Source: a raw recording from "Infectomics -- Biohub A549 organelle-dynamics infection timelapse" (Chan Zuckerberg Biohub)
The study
Live A549 human lung adenocarcinoma cells carrying a fluorescent organelle reporter are imaged in 3D over time on Mantis, a correlative label-free and light-sheet microscope, uninfected or with Zika or dengue virus.

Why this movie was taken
It is one of six Zika fields (MOI 5) in a collection that also has 12 uninfected and 12 dengue fields with this marker; it was not chosen for what it shows and may be uneventful. Top panel: fluorescence, green = G3BP1, a cytosolic protein that gathers in stress granules. A viral sensor (magenta) is listed, but this well shows only background there, so its cells appear to lack it; no channel reports which cells are infected. Bottom panel: label-free phase of the same field, one plane. 22 frames, 27.8 min apart, from 5 to 14.73 h after infection (taking the archive's 'hours post perturbation' as the first frame); 0.190 µm per pixel. Fluorescence is a projection that may not span the cells' whole depth, reduced in size, gamma 0.7, fixed contrast; the brightest parts can saturate. Bleaching, drift and focus are uncorrected. Fields of one well can overlap, so they are not independent replicates.

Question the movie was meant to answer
How, if at all, do G3BP1 distribution and cell appearance change over these hours in a Zika-exposed well?

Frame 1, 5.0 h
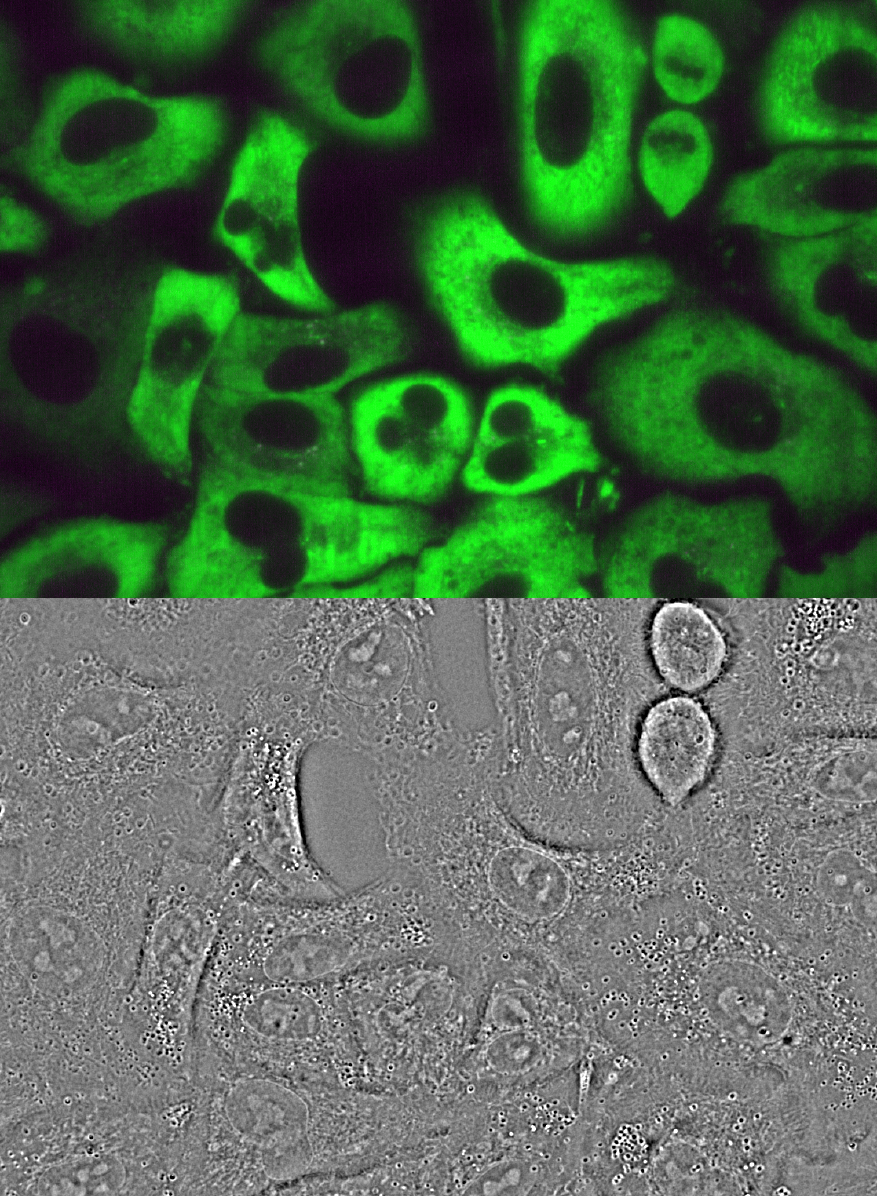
These A549 lung epithelial cells carry fluorescent G3BP1, an RNA-binding protein that normally stays dispersed in the cytosol. From other work, when stress kinases such as PKR phosphorylate eIF2α and translation initiation stalls, mRNA released from ribosomes lets G3BP1 condense into stress granules within tens of minutes. Zika's double-stranded RNA intermediates can trigger PKR, yet Zika virus limits granule assembly and uses G3BP1 for its own replication [PMC6613768]. The experiment asks which outcome, if either, appears as infection proceeds, though nothing here identifies infected cells.

At 5 h the cells look largely unstressed. G3BP1 fills the cytoplasm smoothly and is excluded from nuclei, and its level varies widely between neighbours, probably reflecting uneven reporter expression. A few cells hold tiny faint specks, too sparse to call a stress granule response; some in the weakly labelled cells also appear in the unused viral-sensor channel, so they are probably autofluorescent vesicles rather than G3BP1. The phase view shows spread cells with intact nuclei, prominent nucleoli and many small refractile granules, probably lipid droplets or other vesicles, around the nuclei. Several cells have two nuclei or lobed ones, including the bright adjacent pair.

Two touching cells have rounded up, each with a G3BP1-poor bar where condensed chromosomes would lie. They are probably sister cells late in mitosis, so the cell cycle is still running.

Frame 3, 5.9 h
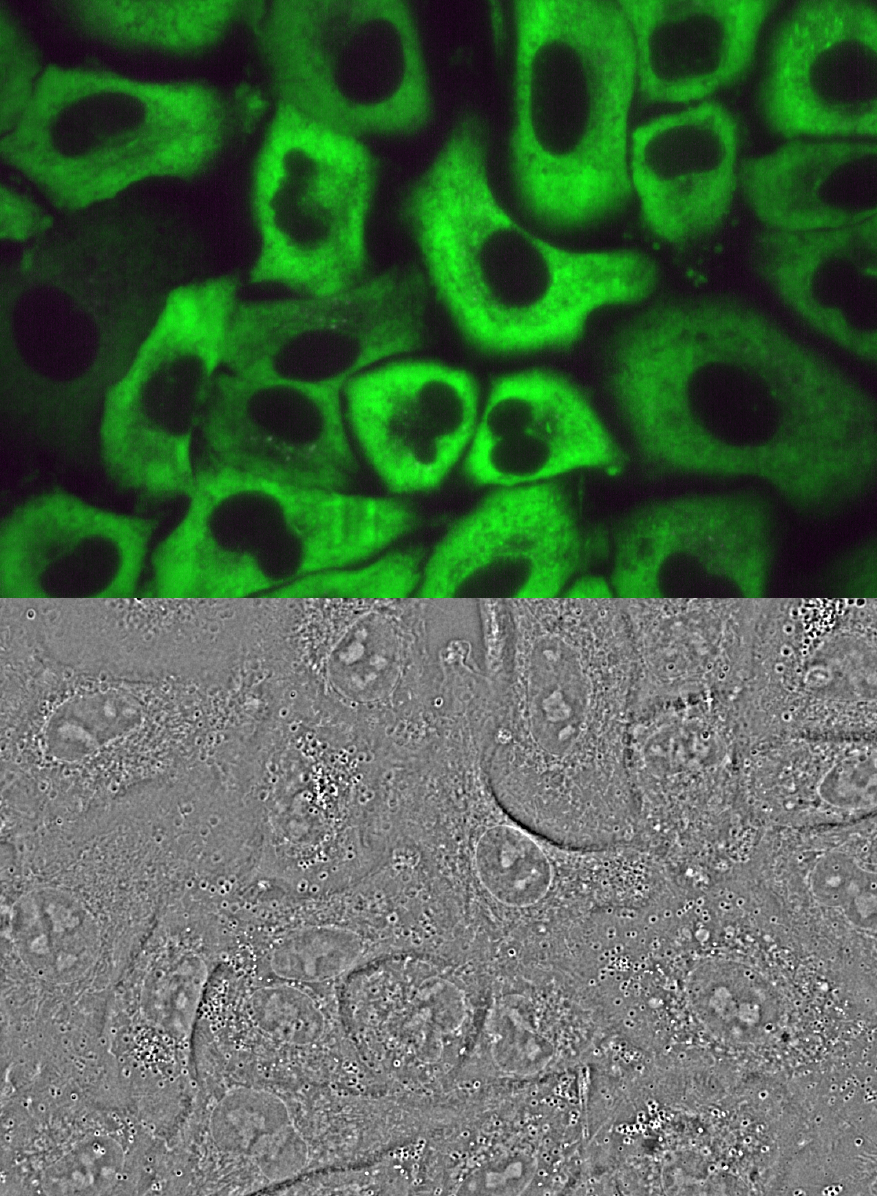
The two rounded cells have left mitosis, which supports reading them as sisters in late division. Within one 28-minute interval both flattened, and the G3BP1-poor bars widened into full nuclear profiles, as expected when chromosomes decondense inside a new envelope that keeps cytosolic G3BP1 out. Small G3BP1-containing blobs appeared around both daughters, most at the lower one's tapered end, probably blebs or membrane fragments formed during re-spreading; only faint ones remain. A dimmer zone beside the lower daughter's new nucleus at 5.5 h probably holds organelles that exclude G3BP1.

The epithelium is also motile. The crescent-shaped cell on the left of the bare gap relaxed and broadened, and phase texture now covers the gap. Fluorescence stays dark over part of it, so the covering lamella is probably too thin, or outside the projected depth, to show G3BP1. In this crescent cell and the left one of the bright pair, apparently separate nuclei now look like joined lobes, so some may be single misshapen nuclei.

G3BP1 remains diffuse, and the few specks have not multiplied, so no stress granule response is visible yet.

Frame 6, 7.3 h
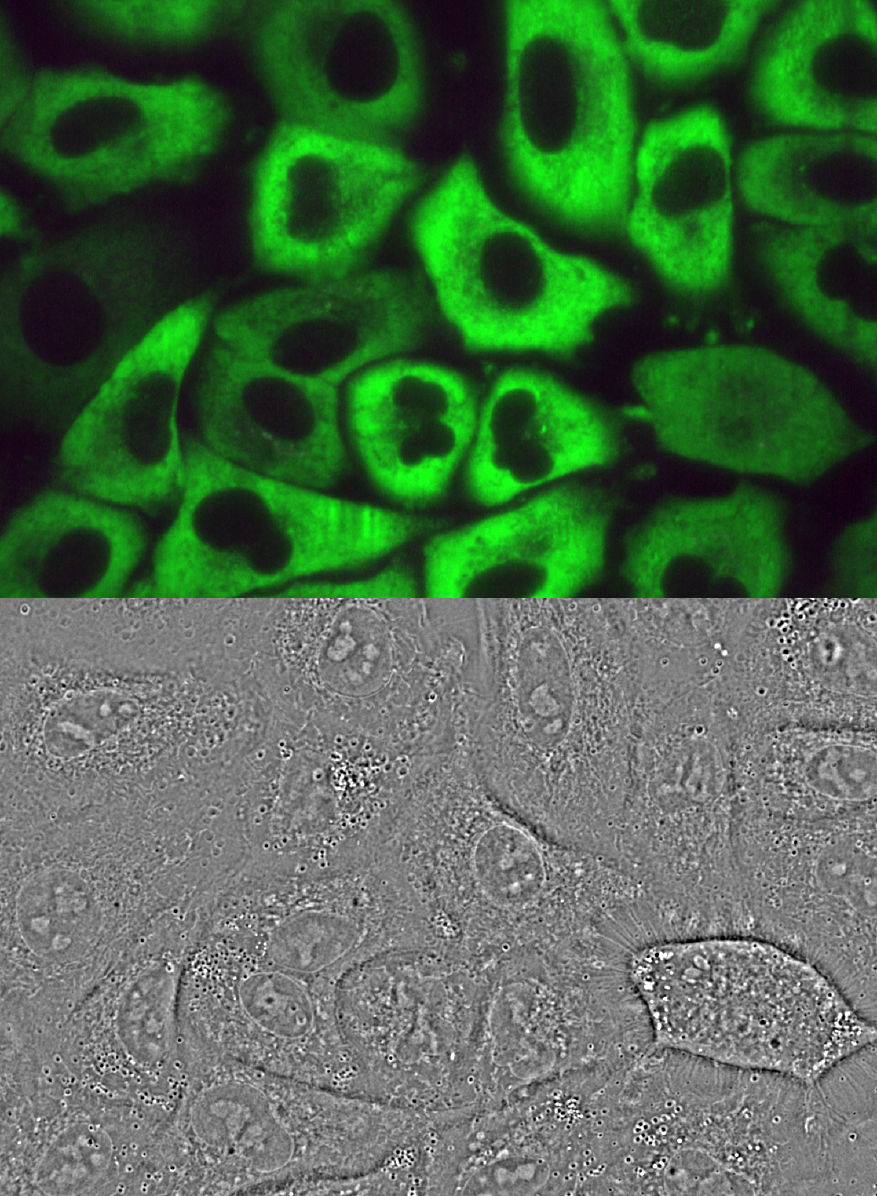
The large, weakly labelled cell to the right of the bright pair abruptly pulled in its edges. It was still spread, with a clear nucleus, at 6.9 h, but by 7.3 h it is compact and angular, with thin retraction fibres still marking its former footprint. Its G3BP1-free nuclear profile has also vanished, leaving nearly even signal across the cell.

Mitotic entry would explain both changes: actomyosin rounds the cell while nuclear envelope breakdown admits cytosolic G3BP1. However, no chromosome-shaped dark zone is visible, so early cell death with a failing nuclear barrier remains possible, as does cytoplasm overlying the nucleus in the projection. The retained G3BP1 argues against gross membrane rupture, and division or fragmentation next would decide.

Elsewhere, the lower daughter keeps spreading and elongating, and the crescent cell, now broad, has lost most of its nuclear lobing. A different cell, the arched one directly above the bright pair, withdraws its upper extension. G3BP1 stays diffuse; the few specks in the bright pair's nuclear indentation persist without multiplying, so there is still no stress granule response.

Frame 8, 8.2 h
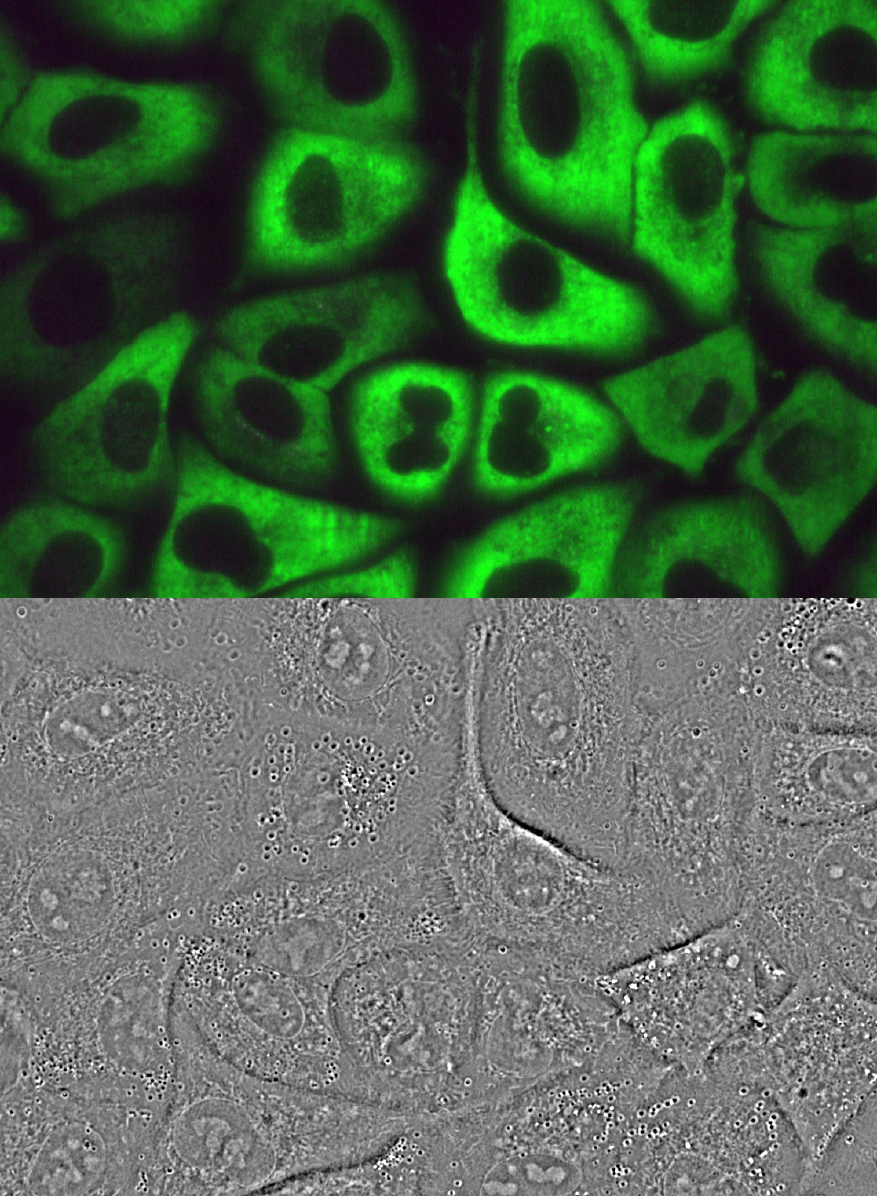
The angular cell was entering mitosis, not dying: it became a smooth sphere about 28 minutes later and by 8.2 h had split into two daughters. Actomyosin tension probably drove the rounding, and the retraction fibres kept the cell anchored and may have guided the daughters' rapid re-spreading into angular shapes. G3BP1 filled the sphere almost evenly, then was excluded from a compact nucleus in the left daughter and from a fainter profile in the right one, as expected once nuclear envelopes re-form. A dim round patch beside the left nucleus could be another nuclear lobe or a vacuole. Both daughters inherited similar, diffuse G3BP1.

The arched cell has shifted down and right and narrowed its upper extension into a long tail, probably a still-attached rear under tension. In the crescent cell to its upper left, some of the clustered vesicles have dispersed around the nucleus, perhaps by microtubule transport, while a group stays on one side. Its nucleus, multilobed while the cell was narrow, is now a smooth oval, so that lobing was reversible and may have come from confinement in a poorly spread cell.

A few specks persist in the bright pair, but no stress granule response appears, and division continues in this exposed well.

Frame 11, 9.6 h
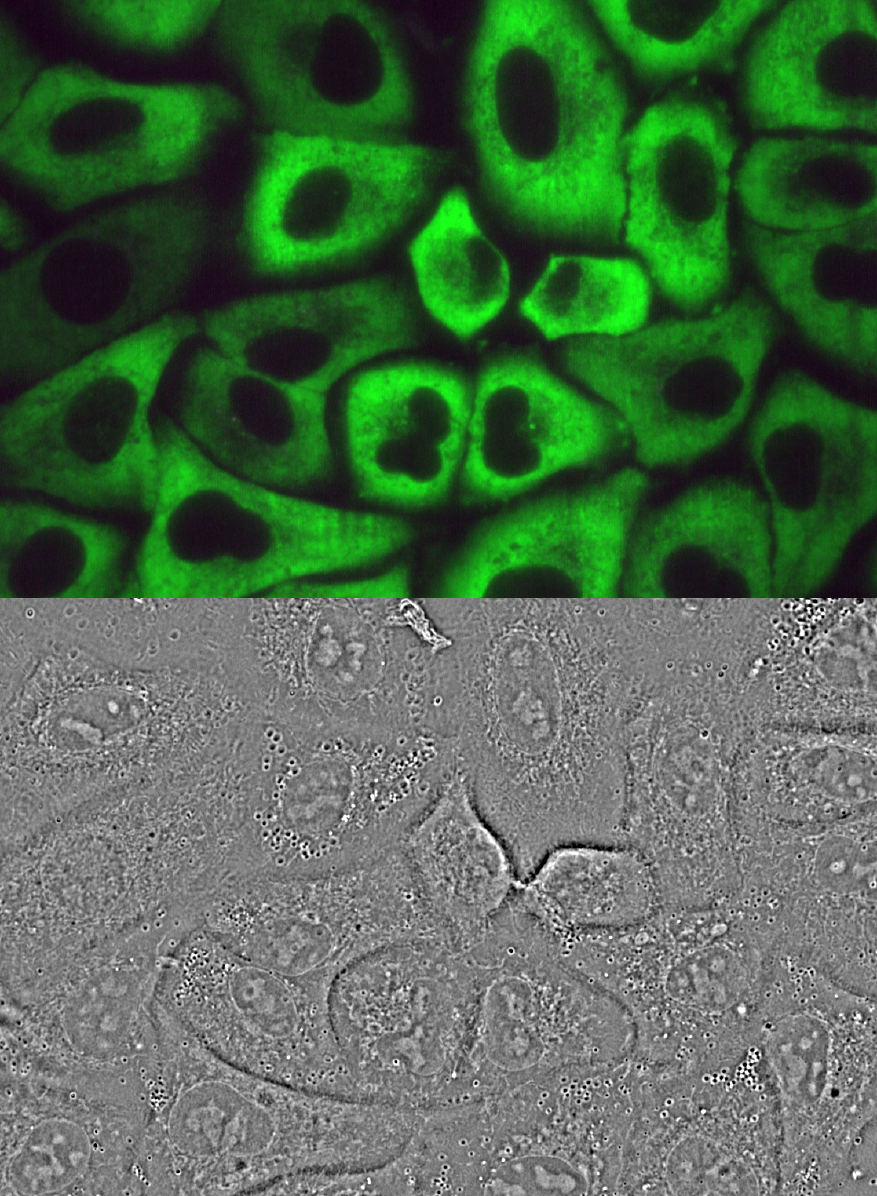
The arched cell completed mitosis, the third division to finish in this field. At 8.2 h it was still spread, with an intact nucleus. By 8.7 h it had rounded and G3BP1 filled the former nuclear area, as expected after envelope breakdown. Two round daughters followed at 9.2 h. By 9.6 h they are re-spreading into angular shapes, still joined by a narrow point that is probably the midbody bridge, with G3BP1 again excluded from their nuclei. Its dimming while round and later recovery probably reflect cell height relative to the projected depth. The tail I read as a migrating rear may partly have been pre-mitotic retraction.

Both new daughters have a dim patch beside the nucleus, like the one in the earlier left daughter, which has since vanished as that cell flattened around one clear nucleus. That argues against a lasting nuclear lobe; it may be a transient organelle-rich zone excluding G3BP1.

Isolated specks persist in the bright pair, but no stress granule response has developed.

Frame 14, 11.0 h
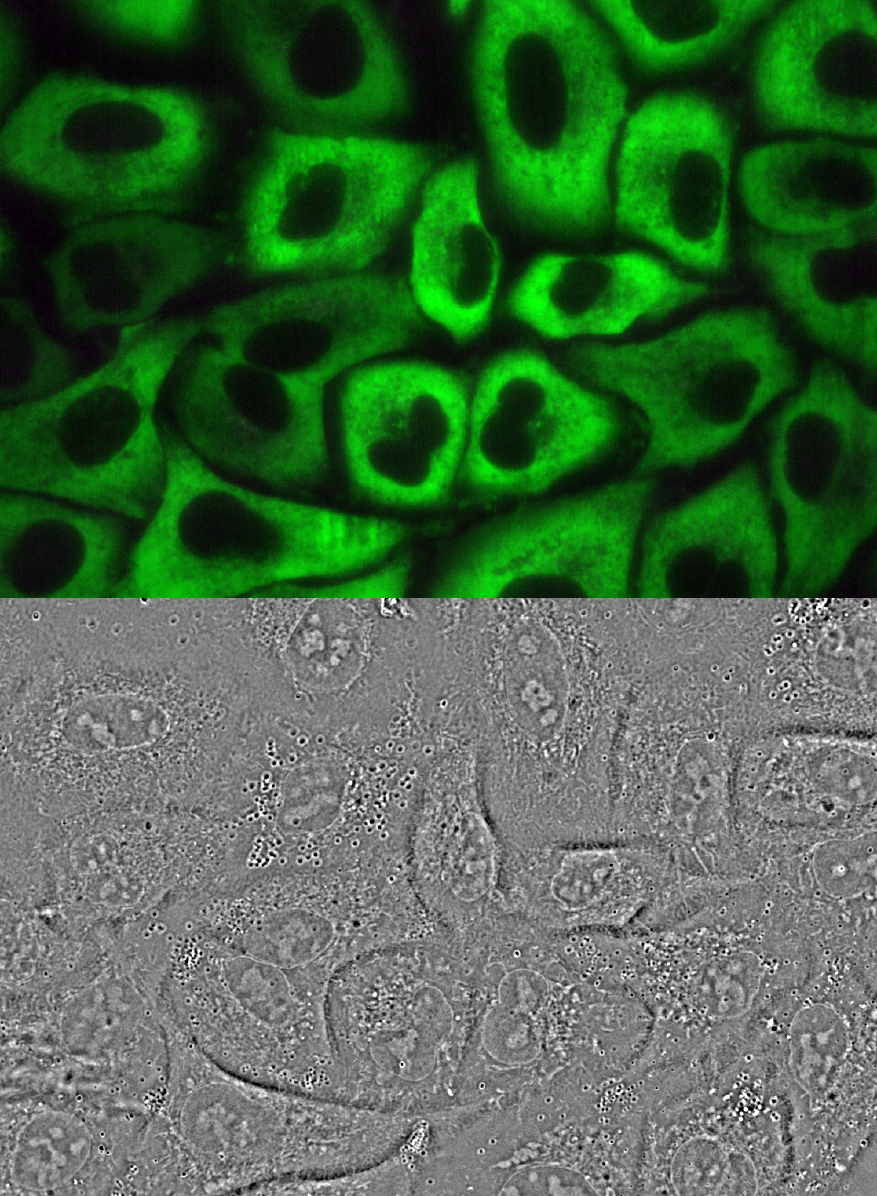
A fourth division has finished: the large, weakly labelled cell at the left, still flat with a G3BP1-free nucleus at 9.6 h, rounded up by 10.1 h with retraction fibres radiating across its old footprint. By 10.6 h it had become two angular daughters joined at a narrow point, probably the midbody bridge. By 11.0 h they are flattening into the cleared area, and the daughter fully in view has nucleoli and excludes G3BP1 from its nucleus, so envelope and nucleolar reassembly are well advanced within about an hour of rounding. Its nucleus is indented into two lobes, although its mother's was a single oval, and a fainter G3BP1-poor patch lies beside it as in other new daughters.

The arched cell's daughters have elongated and lost their direct point contact, consistent with their bridge being cut, though abscission itself is not resolved. Their nuclei have enlarged and the dim patches beside them have faded, again favouring a transient organelle-rich zone.

Specks persist beside the indented nuclei of the bright pair, but G3BP1 elsewhere stays diffuse. Thus no stress granule response is visible at 11 h, though these cells' infection status remains unknown.

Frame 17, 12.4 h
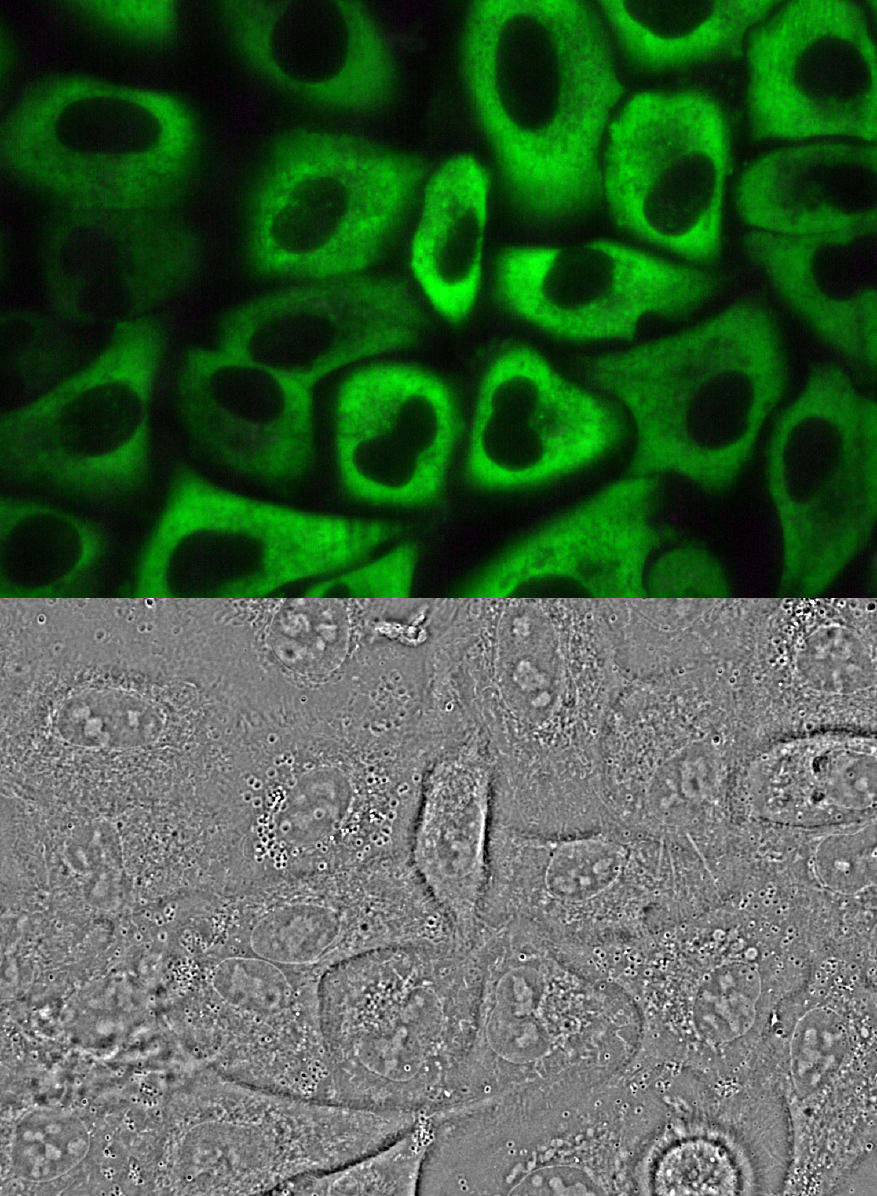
A fifth cell is now in mitosis, at the lower right beside the bright pair. It was still spread at 11.5 h, with a nucleus cleft into two lobes; by 11.9 h it had rounded inside a halo of retraction fibres, and G3BP1 filled it except for a dim zone at the field edge, as expected after envelope breakdown. The part in view is still a sphere at 12.4 h, with no visible cytokinesis. Its weak signal probably reflects rounding partly out of the projected depth rather than G3BP1 loss. A further cell at the lower field edge also retracted to a rounded cap with fibres at 11.9 h, and by 12.4 h an angular cell with a small nucleus is spreading there. This is probably another division, mostly outside the field.

The arched cell's daughters now differ in shape. The right one spreads into a broad, flat cell, while the left stays narrow and steep-edged, its nucleus near a straight margin, perhaps because it adheres less or is squeezed by neighbours.

The bright pair's facing edges have drawn apart in G3BP1. Specks in both cells are fainter but still present, and the whole field has dimmed, so focus probably contributes. G3BP1 elsewhere remains diffuse, giving no sign of stress granule assembly.

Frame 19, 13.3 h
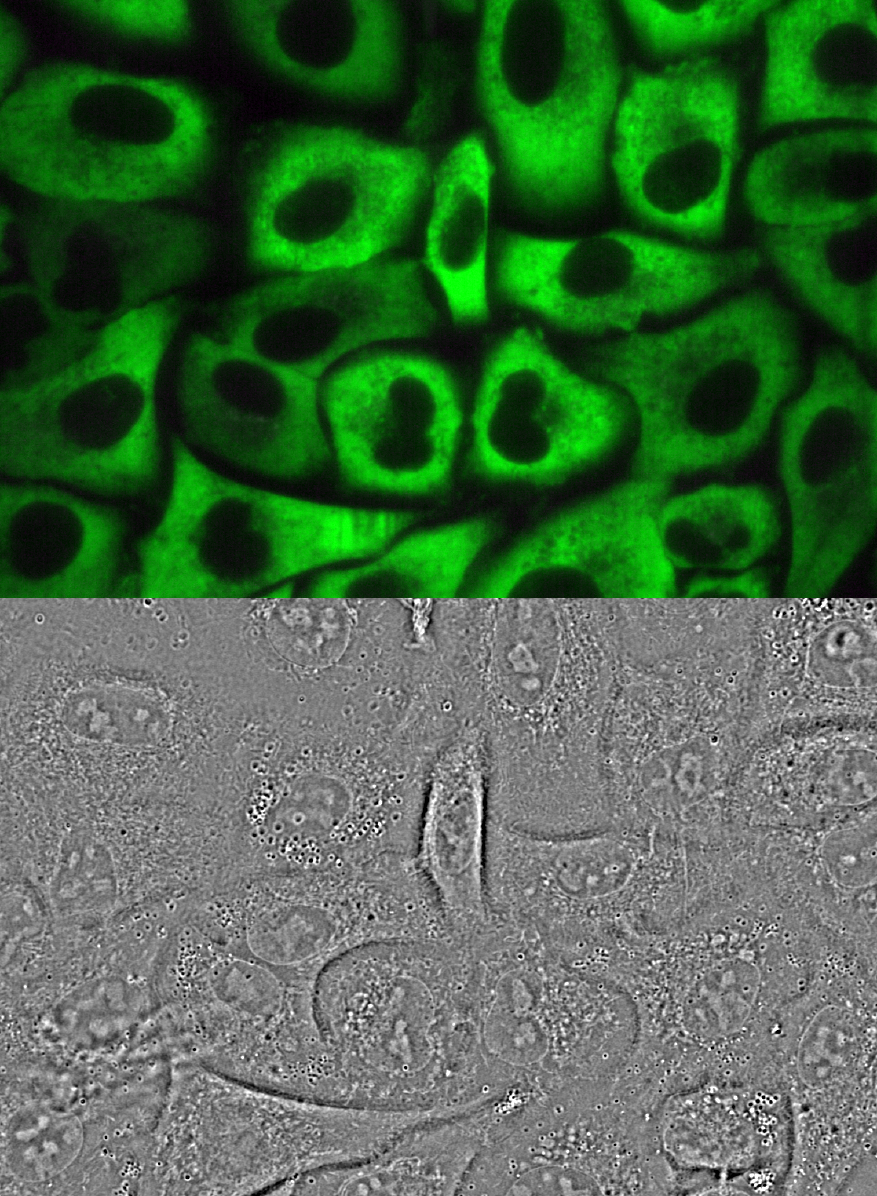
The fifth cell has divided. By 12.9 h the body in view was smaller than the mother and tethered toward the field edge, so it was probably already one daughter; a curved G3BP1-poor bar crossed it, as expected where condensed chromosomes exclude cytosolic protein. By 13.3 h this angular daughter has a clear G3BP1-free nucleus and a narrow bridge to what is probably its sister, cut by the field edge. A smaller dark patch lies at the far end of the former bar, with a dimmer zone in the hollow between. The small patch may be a separate nuclear lobe, since the mother's nucleus was itself cleft in two, while the dimmer zone resembles the organelle-rich patches of other new daughters.

In the bright pair, the left cell's bilobed nucleus has turned so that its indentation faces a vesicle cluster, where G3BP1 is also reduced. Organelles crowding around the centrosome could explain both, though this movie does not mark it. Several specks are visible in the right cell's indentation, so their earlier fading was probably partly focus.

The arched cell's left daughter remains narrow and steep-edged instead of spreading like its sister. G3BP1 elsewhere stays diffuse, so cells here still divide without a visible stress granule response.

